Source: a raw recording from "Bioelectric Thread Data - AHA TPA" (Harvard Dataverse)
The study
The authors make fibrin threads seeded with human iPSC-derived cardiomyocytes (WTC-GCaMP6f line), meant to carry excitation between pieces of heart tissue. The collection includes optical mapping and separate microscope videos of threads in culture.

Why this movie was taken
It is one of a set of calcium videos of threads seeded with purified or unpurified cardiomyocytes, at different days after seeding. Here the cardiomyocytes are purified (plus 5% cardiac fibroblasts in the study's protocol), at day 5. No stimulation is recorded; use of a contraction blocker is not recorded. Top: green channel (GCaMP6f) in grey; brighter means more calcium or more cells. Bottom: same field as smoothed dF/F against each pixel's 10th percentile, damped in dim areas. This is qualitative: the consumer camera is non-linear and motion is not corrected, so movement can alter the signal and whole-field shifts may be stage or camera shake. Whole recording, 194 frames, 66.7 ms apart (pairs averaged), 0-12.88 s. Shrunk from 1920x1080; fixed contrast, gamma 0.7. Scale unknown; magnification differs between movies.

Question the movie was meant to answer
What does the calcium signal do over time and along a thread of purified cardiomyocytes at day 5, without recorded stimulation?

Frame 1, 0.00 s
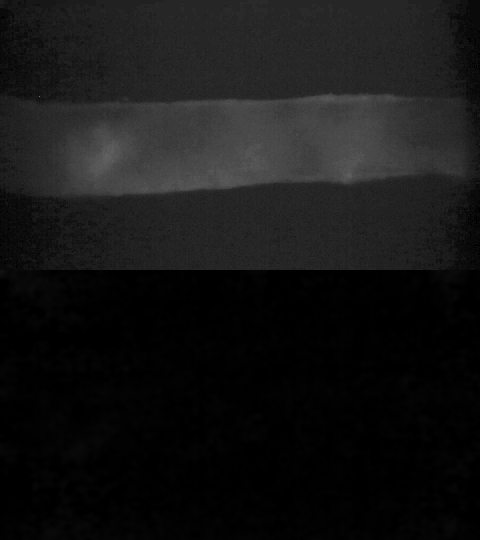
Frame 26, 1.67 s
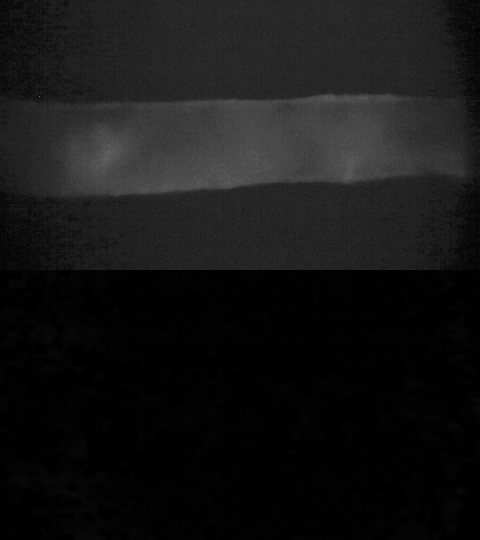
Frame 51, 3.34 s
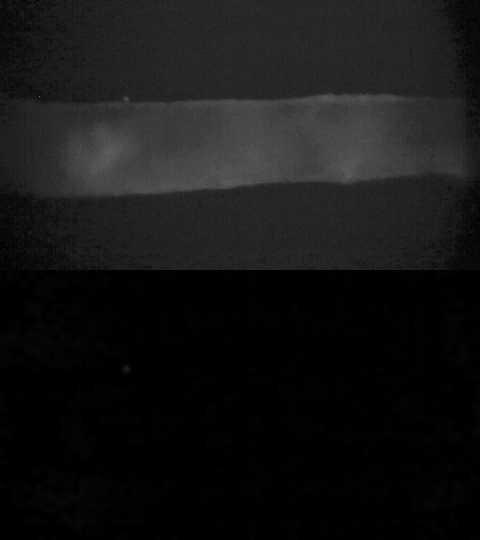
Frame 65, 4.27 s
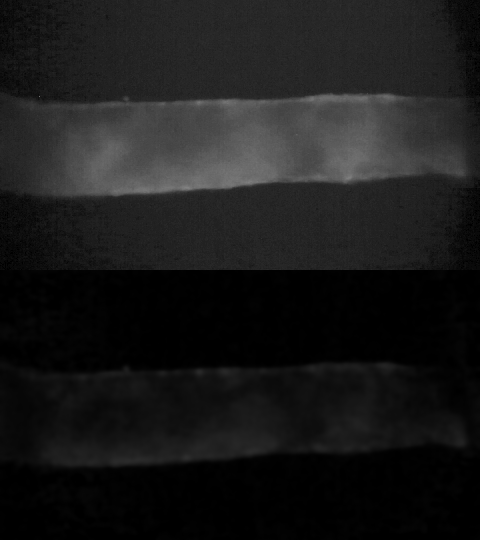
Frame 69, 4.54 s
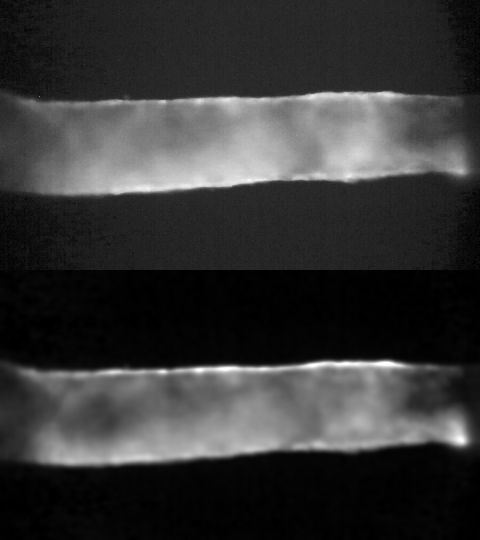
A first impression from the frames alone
A marginal cell or small cluster runs its own slow calcium cycle of about 5 s. Seen: the site fades at 0-0.6 s, rises from about 2.6 s, 7.6 s and 12.5 s, and goes dark in between. The rise seen whole lasts about 2.6 s with a plateau. Neighbours never respond to it. Known: cardiac action-potential transients usually peak within a few hundred milliseconds, whereas fibroblasts, progenitors and other non-excitable cells can show seconds-long store oscillations through IP3 receptors. Inference: this may be a residual non-myocyte from the GCaMP line in a purified culture (added fibroblasts would be visible only if they carry the reporter), or an uncoupled myocyte with spontaneous store release. Either would be a calcium oscillator living on the thread surface.

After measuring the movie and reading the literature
A lone spot keeps its own calcium rhythm
One spot of about cell size stuck to the edge of a beating heart-cell thread lights up with calcium about every 5 seconds while the thread is at rest, and showed no large response in the single thread beat that could test it.

Untested first: cell type, calcium source and gap-junction coupling cannot be tested in this movie, and the beat test could be made on one beat at one site.

The spot is real. On the upper margin of the purified day-5 thread, a dot about 6 px wide brightens and fades at a fixed place, from 2.5 to about 22 units over noise of 0.34. It rises at 2.89, 7.94 and 12.59 s: two whole events, one tail and one start, 4.65-5.05 s apart. It rides with the thread edge, and none of 375 control positions varies by more than 2.8 units against 25.9.

Averaging frame pairs (66.7 ms), fourfold shrinking and fixed contrast cannot create a local signal lasting 2.7 s. Shrinking does prevent a count of cells, and the camera's non-linearity makes amplitudes approximate. The dF/F panel was not used, and the whole recording was available.

Both whole events, and five of five at a margin site in the day-3 purified movie, start while the thread is at rest. Of two thread beats, the first falls in the decay of an event and leaves its shape unchanged. The second falls in the silent phase: the change is -0.72 against -0.37 +/- 2.02 at 27 control columns, while injected events of 20% and 50% would have read 6.05 and 11.6 against 2.36 seen. A response above 20-25% is excluded, 1 of 1.

Against this reading: that beat came about 1.2 s after the previous event ended, so the site may have been refractory; the next event came early (4.65 s); thread pixels just below rose 1.33 units, perhaps by blur; the day-3 intervals are irregular (2.67-4.27 s) and its response to the beat is unreadable; the best day-7 spot brightens with the beat. Unpurified movies had weak or no power.

The reader's argument from speed is weak. This thread takes 0.7 s to peak with a 1.07 s transient, against 1.57 s for the spot, and the day-3 site is no slower than its thread. Human iPSC-cardiomyocytes elsewhere cycle every 5-6 s. I lead with a poorly coupled immature cardiomyocyte (about 50%) over a residual non-myocyte (about 30%); the record guarantees only >80% cTnT+ cells.

The nearest paper opened, PMC9970973, has slow automaticity and incomplete coupling in 2D. What is left as new is only the setting. Long native-resolution recording, then troponin, vimentin and connexin-43 staining of the site, would decide.

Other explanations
1. Residual non-myocyte of the GCaMP line with IP3-receptor store oscillations, about 30%. For: the record guarantees only >80% cTnT+ cells; slow rise; no large response to the beat. Against: the cardiac stem cells in the paper opened are far slower (0.3-0.75 per min, 40-90 s). No drug or stain here tests it.
2. Myocyte with store release independent of voltage, about 10%; not separable in this movie.
3. A coupled cell that was refractory at the second beat: cannot be excluded, 1 test beat.
4. Beat or stretch advances the next event: 1 case for it (4.65 s), 1 case against (5.05 s after the first beat); undecided.
5. Debris, refocusing or motion, <3%: contradicted by checks.
6. Added cardiac fibroblast: unlikely unless it carries the reporter; GCaMP is named only for the iPSC line.

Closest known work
Nearest: PMC9970973 (opened, passages): hiPSC-CM culture with spontaneous transients 6.25 s apart; co-cultures at 5-5.5 s in which only a share of adult cells is coupled. Same: slow automaticity, incomplete coupling. Differs: 2D; the uncoupled cells are adult rat cells. Left as new: only the setting, a lone oscillating site on a beating fibrin thread.
PMC5059139 (opened): asynchronous single-cell oscillations in the mouse cardiac crescent, time to peak 0.79-11.9 s; before any beat, <3 per min, rarely repeating.
PMC7646077 (opened): GCaMP human cardiac stem cells, NCX/IP3-dependent oscillations, far slower.
PMC3069979 (opened): hiPSC-CMs, rhythmic L-type-dependent transients with an IP3 contribution.
PMC6004416 (opened): hPS-CM on fibrin microthreads; the passages returned mention no lone oscillators.

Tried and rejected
Raw ROI trace gave false peaks when the edge moved about 3 px into it; replaced by an edge-tracked trace. First scan confounded by thread decay; repeated in strict quiet windows. Injection showed unpurified day 5 untestable. 'Too slow for a cardiac cell' rejected as weak: the threads take 0.5-0.9 s to peak. Beat test at the day-3 site run and uninformative. My earlier wording 'evokes nothing' narrowed to 'nothing above 20-25%'. A further search was refused.

